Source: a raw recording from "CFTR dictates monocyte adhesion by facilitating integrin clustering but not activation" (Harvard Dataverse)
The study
The authors ask how CFTR, the channel mutated in cystic fibrosis, affects monocyte adhesion. They film monocytes in flow chambers with or without the chemokine CCL2 and with 0, 10 or 50 µM CFTR inhibitor.

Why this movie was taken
It is one of many fields recorded over three experiment days to compare conditions. This one has no inhibitor and no CCL2 (the latter inferred from the folder label NA, 'Vehicle' in the sheets). The monocytes' source is not recorded for this assay. The paper describes a chamber coated with P-selectin and ICAM-1. Shear stress and time since perfusion began are unknown. 'Adherence' names the assay, not the behaviour of each cell. Images are greyscale transmitted light with DIC-like relief; nothing is fluorescently labelled, so integrins cannot be seen. Dark bands at top and bottom appear to be the channel walls. Single view, 512 x 512 px, about 0.97 µm per pixel (inferred). All 30 raw frames are shown, 0.1 s apart (rate inferred), 0 to 2.9 s, without registration or shading correction. Cell density differs between fields.

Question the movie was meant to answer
Under flow, without CCL2 or inhibitor, which monocytes move, which stay in place, and how does each behave over about 3 s?

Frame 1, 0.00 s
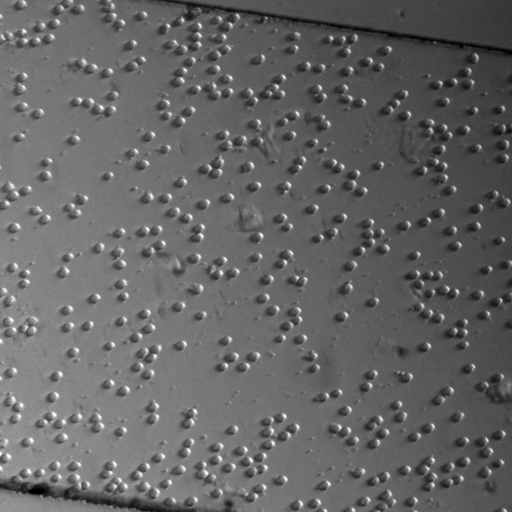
Monocytes in this chamber are being asked to hold on against flow. The coating described in the paper supplies two partners: P-selectin, which binds PSGL-1 on the monocyte through fast, short-lived bonds that support tethering and rolling, and ICAM-1, which binds β2 integrins such as LFA-1 and Mac-1. In other work, CCL2 acting through CCR2 switches these integrins to a high-affinity state, turning rolling into arrest. The study asks whether CFTR, an anion channel, influences that adhesion. This field, with neither CCL2 nor inhibitor, gives the baseline, in which P-selectin contacts and any resting integrin activity must do the work.

Several hundred cells already lie across the chamber floor between its walls, mostly in similar focus, so they are probably at or very near the coated surface. They are compact and round, roughly 11 µm across, with no obvious spreading or polarised front, as expected of monocytes that have not begun to crawl. Many sit alone, while others form pairs, short strings and small clusters, perhaps because captured cells help catch later arrivals, or simply because cells settled together. One frame cannot separate firm arrest from slow rolling or resting contact; displacement over the next 3 s must do that.

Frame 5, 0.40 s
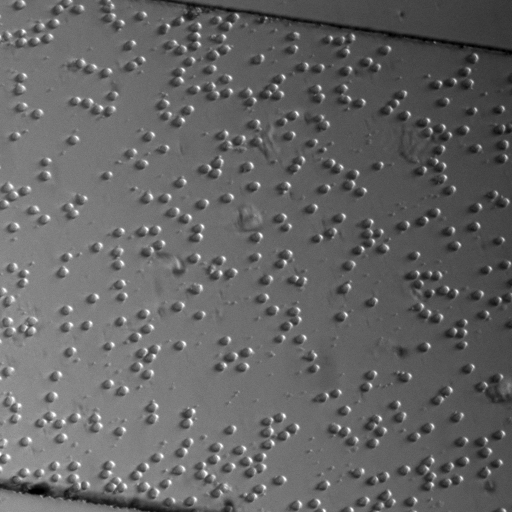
Flow is pulling almost all of these monocytes slowly downstream, and they differ in how well they resist. Typically a cell moves about 0.6 µm in 0.4 s, and about three-quarters move less than 1 µm, yet nearly all the shifts point the same way along the channel while the walls and fixed marks on the floor stay put, so this is not stage drift. Roughly a fifth cover 1 to 2 µm, and only a handful scattered through the field cover 3 to 4 µm. These cells are probably rolling slowly as rear bonds break and new ones form ahead, although cells sliding along the floor could look similar.

One monocyte in a small group shows the stop-and-go version. It moves about 2 µm in 0.2 s, jumps about 5 µm within the next 0.1 s, then nearly stops beside a neighbour. That fits a brief loss of its load-bearing bonds followed by recapture, perhaps by P-selectin or by contact with the neighbour. The few cells that do not move could be arrested through integrins or merely between steps; 0.4 s is too short to tell.

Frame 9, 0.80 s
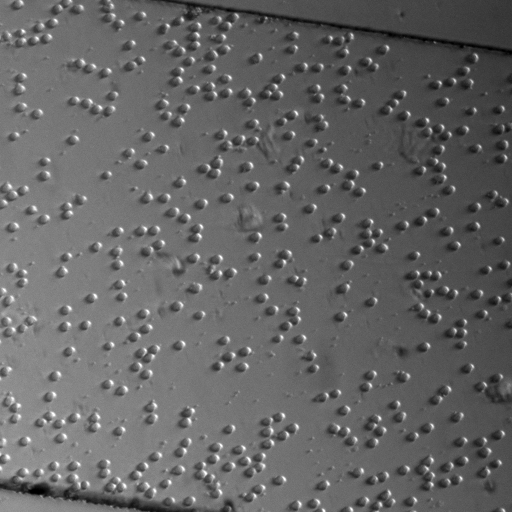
Release now joins slow rolling as a fate in this field. In a five-cell cluster near the downstream end, one monocyte keeps its place through 0.60 s. By 0.70 s it has jumped roughly 14 µm, more sideways than downstream, into the space between its neighbours, and by 0.80 s it can no longer be followed. Its last bonds probably failed together, too quickly for P-selectin or ICAM-1 to recapture it there, so flow carried it on toward the nearby edge of the view. Its four neighbours stay, so this was one cell losing grip, though whether a collision triggered it is unclear.

Elsewhere the slow downstream creep continues: most monocytes still move less than 1 µm in 0.4 s, and only a handful cover 3 to 6 µm, or about 8 to 15 µm/s. One of these moves from diagonally behind its partner to alongside it, about 6 µm in uneven steps with one of about 3 µm in 0.1 s, as expected if its bonds break and re-form a few at a time. Without added CCL2, most cells therefore hold or roll very slowly.

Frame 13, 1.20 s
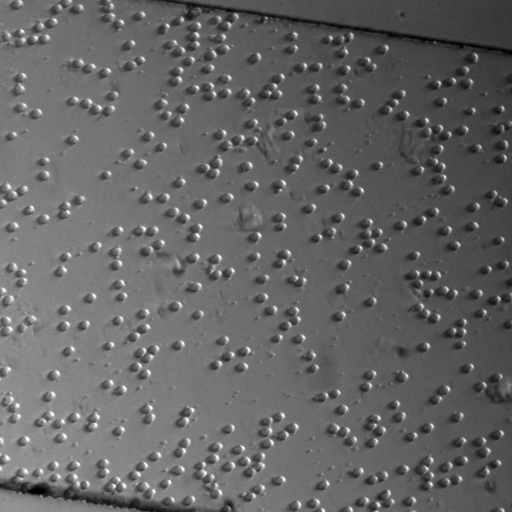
Slow, bond-limited rolling dominates this interval, and I see no monocyte clearly break free. Most cells creep less than 1 µm downstream in 0.4 s, while about one in twenty, scattered across the chamber, cover 2 to 3 µm (roughly 5 to 8 µm/s). Neighbours so close together feel similar flow, so the difference probably lies in the cells or the patch of coating beneath them, such as PSGL-1 or P-selectin density, or a few engaged integrins.

The fastest tracked cell belongs to a touching pair nearer the lower wall: it advances about 5 µm, mostly by 1.00 s, while its partner follows by about 2.5 µm. In the pair whose rear member had just drawn alongside its partner, both cells also advance, by about 2.5 and 1.5 µm, and stay in contact, with the formerly trailing cell now slightly ahead. Cell-to-cell contact may couple such pairs, although unequal steps also fit two cells rolling independently. Because slow and faster cells grade into each other, movers and holders are better seen as a range of speeds.

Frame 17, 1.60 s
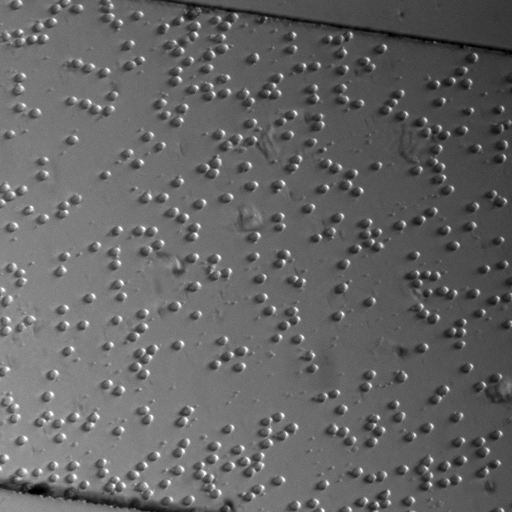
Most monocytes keep rolling slowly and unevenly, but one hugging the lower wall now breaks free. Wedged among held neighbours, it shifts about 3 µm by 1.30 s and is gone from its place by 1.40 s, and a faint moving blur then runs along the wall, about 50 µm downstream by 1.60 s. Its last bonds probably failed and flow is carrying it close to the wall, while the neighbours it touched stay.

Touching monocytes do not necessarily move together either. Also toward the lower wall, one member of a pair advances about 3 µm while its partner barely moves; in another pair both advance, by about 2 and 3 µm. Contact with a neighbour therefore does not fix a cell's speed, and each cell's own bonds to the floor probably matter more.

A faster slip occurs near the upper wall, where the last cell in a short column blurs and is probably the one found about 10 µm away, downstream and slightly sideways, by 1.60 s. It stays near the floor, so recapture is possible. The persistent slow motion fits transient P-selectin bonds, but integrin contributions cannot be separated here.

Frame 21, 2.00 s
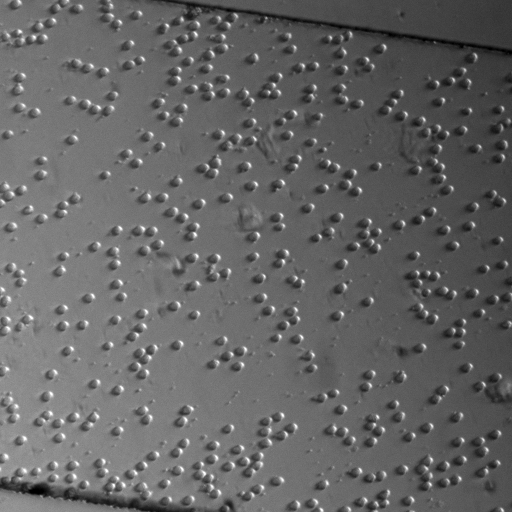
One monocyte now gives the clearest slip and recapture so far. In a close pair toward the lower wall, the downstream member creeps only about 1 µm until 1.80 s, sits about 10 µm farther downstream by 1.90 s, then advances only about another 1 µm by 2.00 s. Its partner shifts about 1 µm. The cell's load-bearing bonds probably failed almost together, and new ones caught it within 0.1 s; fast-forming P-selectin-PSGL-1 bonds are good candidates, although ICAM-1 binding cannot be excluded. At the downstream end of the lower wall, a cell settles by 1.80 s where none had been, probably the one released from the wall group about 65 µm upstream.

Another monocyte lets go completely. The lower cell of a pair in the upper half is still beside its neighbour at 1.90 s but blurred and shifted about 2 µm; at 2.00 s its place is empty and a faint streak about 30 µm long runs downstream from it, probably the freed cell smeared by its motion during the exposure. Elsewhere most cells still shift less than 1 µm, with one near the upper wall moving about 5 µm. A monocyte that seems held is therefore not necessarily arrested, since slow movement can give way abruptly.

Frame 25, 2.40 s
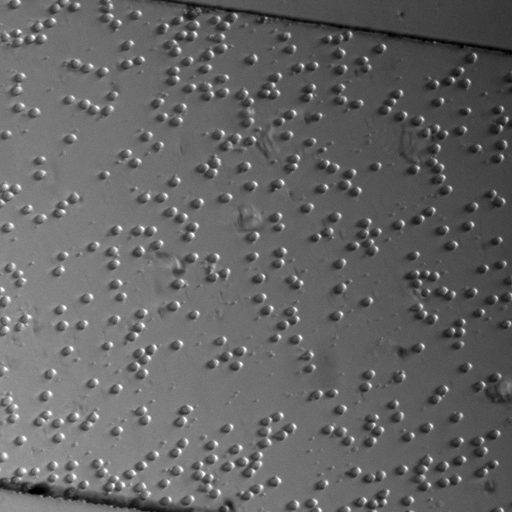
Flow now redeposits a monocyte on the floor, a recapture after free flight. In the upper half, a cell absent from this spot at 2.00 s appears blurred at 2.10 s beside a pair, about 47 µm downstream of where another had just let go, with the faint 2.00 s streak pointing from one place toward the other. It is probably that released cell, carried at over 200 µm/s, rather than a newcomer from the bulk flow. It looks sharp at 2.20 s, having moved only about 4 µm, then skips about 20 µm downstream and slightly sideways into the gap between two others by 2.40 s. It has probably tethered briefly through P-selectin-PSGL-1, without yet enough bonds to hold.

A lone monocyte near mid-chamber shows slip and braking: it moves about 11 µm by 2.10 s, then only 1 to 2.5 µm per 0.1 s, about 15 µm in all. New bonds probably took up the load progressively rather than arresting it. Nearby, one member of a pair creeps about 5 µm, mostly after 2.20 s, while its partner barely moves. Near the lower wall, one cell in a column blurs and slips about 7 µm by 2.40 s. Most other cells still shift less than 1 µm.

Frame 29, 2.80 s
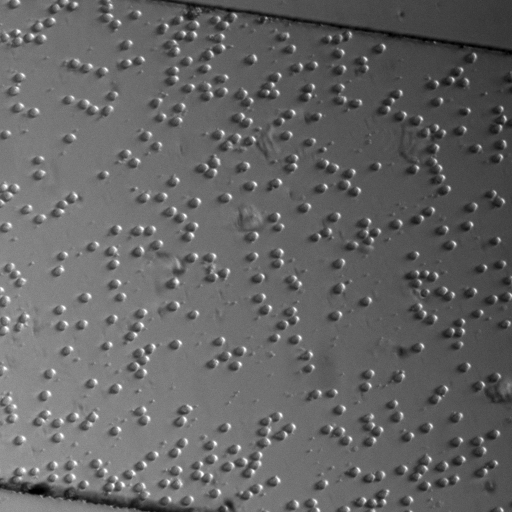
The monocyte just redeposited in the upper half now brakes, completing its recapture. It travels about 5 µm by 2.50 s, lies against a held neighbour, then moves only about 1 µm or less per 0.1 s. Additional P-selectin-PSGL-1 bonds probably share its load, although the neighbour may have helped stop it; this is slowing, not proof of integrin-mediated arrest.

Other monocytes let go meanwhile. Near the lower wall, one leaves a group after 2.40 s, and a blurred cell about 26 µm downstream at 2.50 s is sharp and slow by 2.60 s, probably the same cell recaptured. The lowest monocyte of a mid-chamber cluster creeps about 3 µm by 2.70 s, then blurs and shifts another 3 µm by 2.80 s while the others stay, so it is probably lifting off the floor as its last bonds fail.

The lone mid-chamber monocyte that had slipped keeps rolling, about 5 µm or 13 µm/s, while most shift less than 1 µm. Without added CCL2, most cells keep their hold, and those that lose it can be caught again a few cell lengths downstream.

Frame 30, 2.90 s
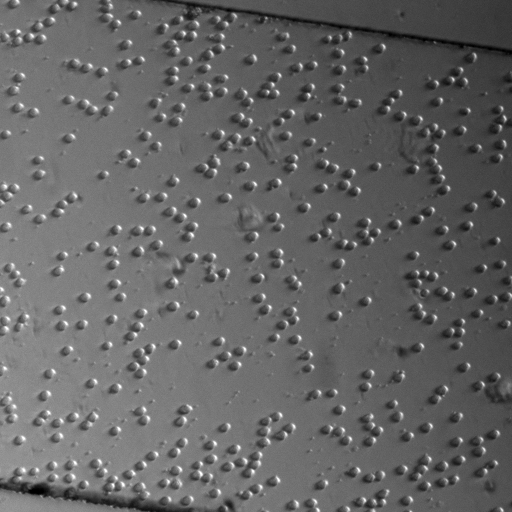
The mid-chamber monocyte that blurred at 2.80 s has now left its cluster, and its release probably ended in recapture. By 2.90 s its place below the four held cells is empty, and a sharply focused cell sits on the downstream side of a nearby monocyte that previously stood alone. If the freed cell passed over or around that neighbour, it travelled about 25 µm in 0.1 s before new bonds, probably P-selectin-PSGL-1, caught it. Alternatively, it struck the neighbour, pushed it about 11 µm downstream and took its place; one frame step cannot distinguish these, nor show whether the cell will stay. Either way, letting go has not carried a cell far from the floor.

Most other monocytes shift well under 1 µm in this last 0.1 s. Over nearly 3 s, this baseline population shows mostly very slow downstream movement, with a few cells holding nearly still, scattered faster rolling, abrupt slips, and releases usually followed by recapture. Whether long holders have engaged integrins cannot be seen.

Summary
Monocytes in this chamber grip the floor through bonds that continually fail and re-form under flow. On the coating described in the paper, PSGL-1 bonds to P-selectin probably support slow rolling, while β2 integrins on ICAM-1 could hold cells more firmly. Several hundred round cells were already down at 0 s, so most capture happened earlier.

Small shifts, about 0.6 µm per 0.4 s, add up. Of 367 cells followed throughout, half end more than 5 µm downstream at 2.90 s and two-thirds end 3 to 8 µm away, while the walls and floor marks stay put. Most are therefore probably rolling slowly, at roughly 1 to 3 µm/s; about 15% go farther than 8 µm, and only about 8% stay within 2 µm. Slips and releases punctuate this. One cell was lost toward the downstream edge at 0.60 to 0.80 s, one slipped and was caught at 1.80 to 2.00 s, and others let go at 1.30 to 1.40, 1.90 to 2.00, 2.40 to 2.50 and 2.80 to 2.90 s. Each of these last four releases was followed by a cell settling 25 to 65 µm downstream, probably the same cell recaptured.

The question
The movie answers this partly. It shows clearly, comparing 0 with 2.90 s, that without CCL2 or inhibitor nearly all monocytes remain near the floor, most creep downstream, and a few barely move. Adjacent cells can differ greatly. Individual slips, releases and braking show at 0.60 to 0.80, 1.30 to 1.80, 1.80 to 2.00, 1.90 to 2.80 and 2.40 to 2.90 s, although identities across fast jumps are inferred. No clear capture from the bulk flow was seen.

It does not show which bonds act, whether cells roll or slide, or whether still cells are arrested by integrins: 3 s is short, and apparent holders sometimes slip. Shear stress is unknown, and one baseline field says nothing about how CCL2 or CFTR changes adhesion.

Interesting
1. Touching monocytes can behave differently: in a pair near the upper wall, one member stays within about 1 µm over 2.9 s while its partner moves about 7 µm, mostly after 1.6 s. This suggests differences in receptors or coating beneath each cell. I am confident of the motion, less of the cause. PSGL-1 and active-integrin staining after tracking, plus coating maps, would test it.

2. Neighbours may help catch or dislodge cells. A monocyte released at 2.00 s probably stopped beside a held cell, whereas another moved about 10 µm up to a cluster by 2.40 s and then let go. Confidence is low, with few events. Compare stopping and release rates with and without contact across densities, and block L-selectin or PSGL-1.

3. Several slips cover about one cell diameter within 0.1 s before braking, while full releases run several diameters. Bond re-formation may limit their length, perhaps aided by membrane tethers. Confidence is moderate for the slips, low for tethers. Film faster, with membrane label and P-selectin blockade.

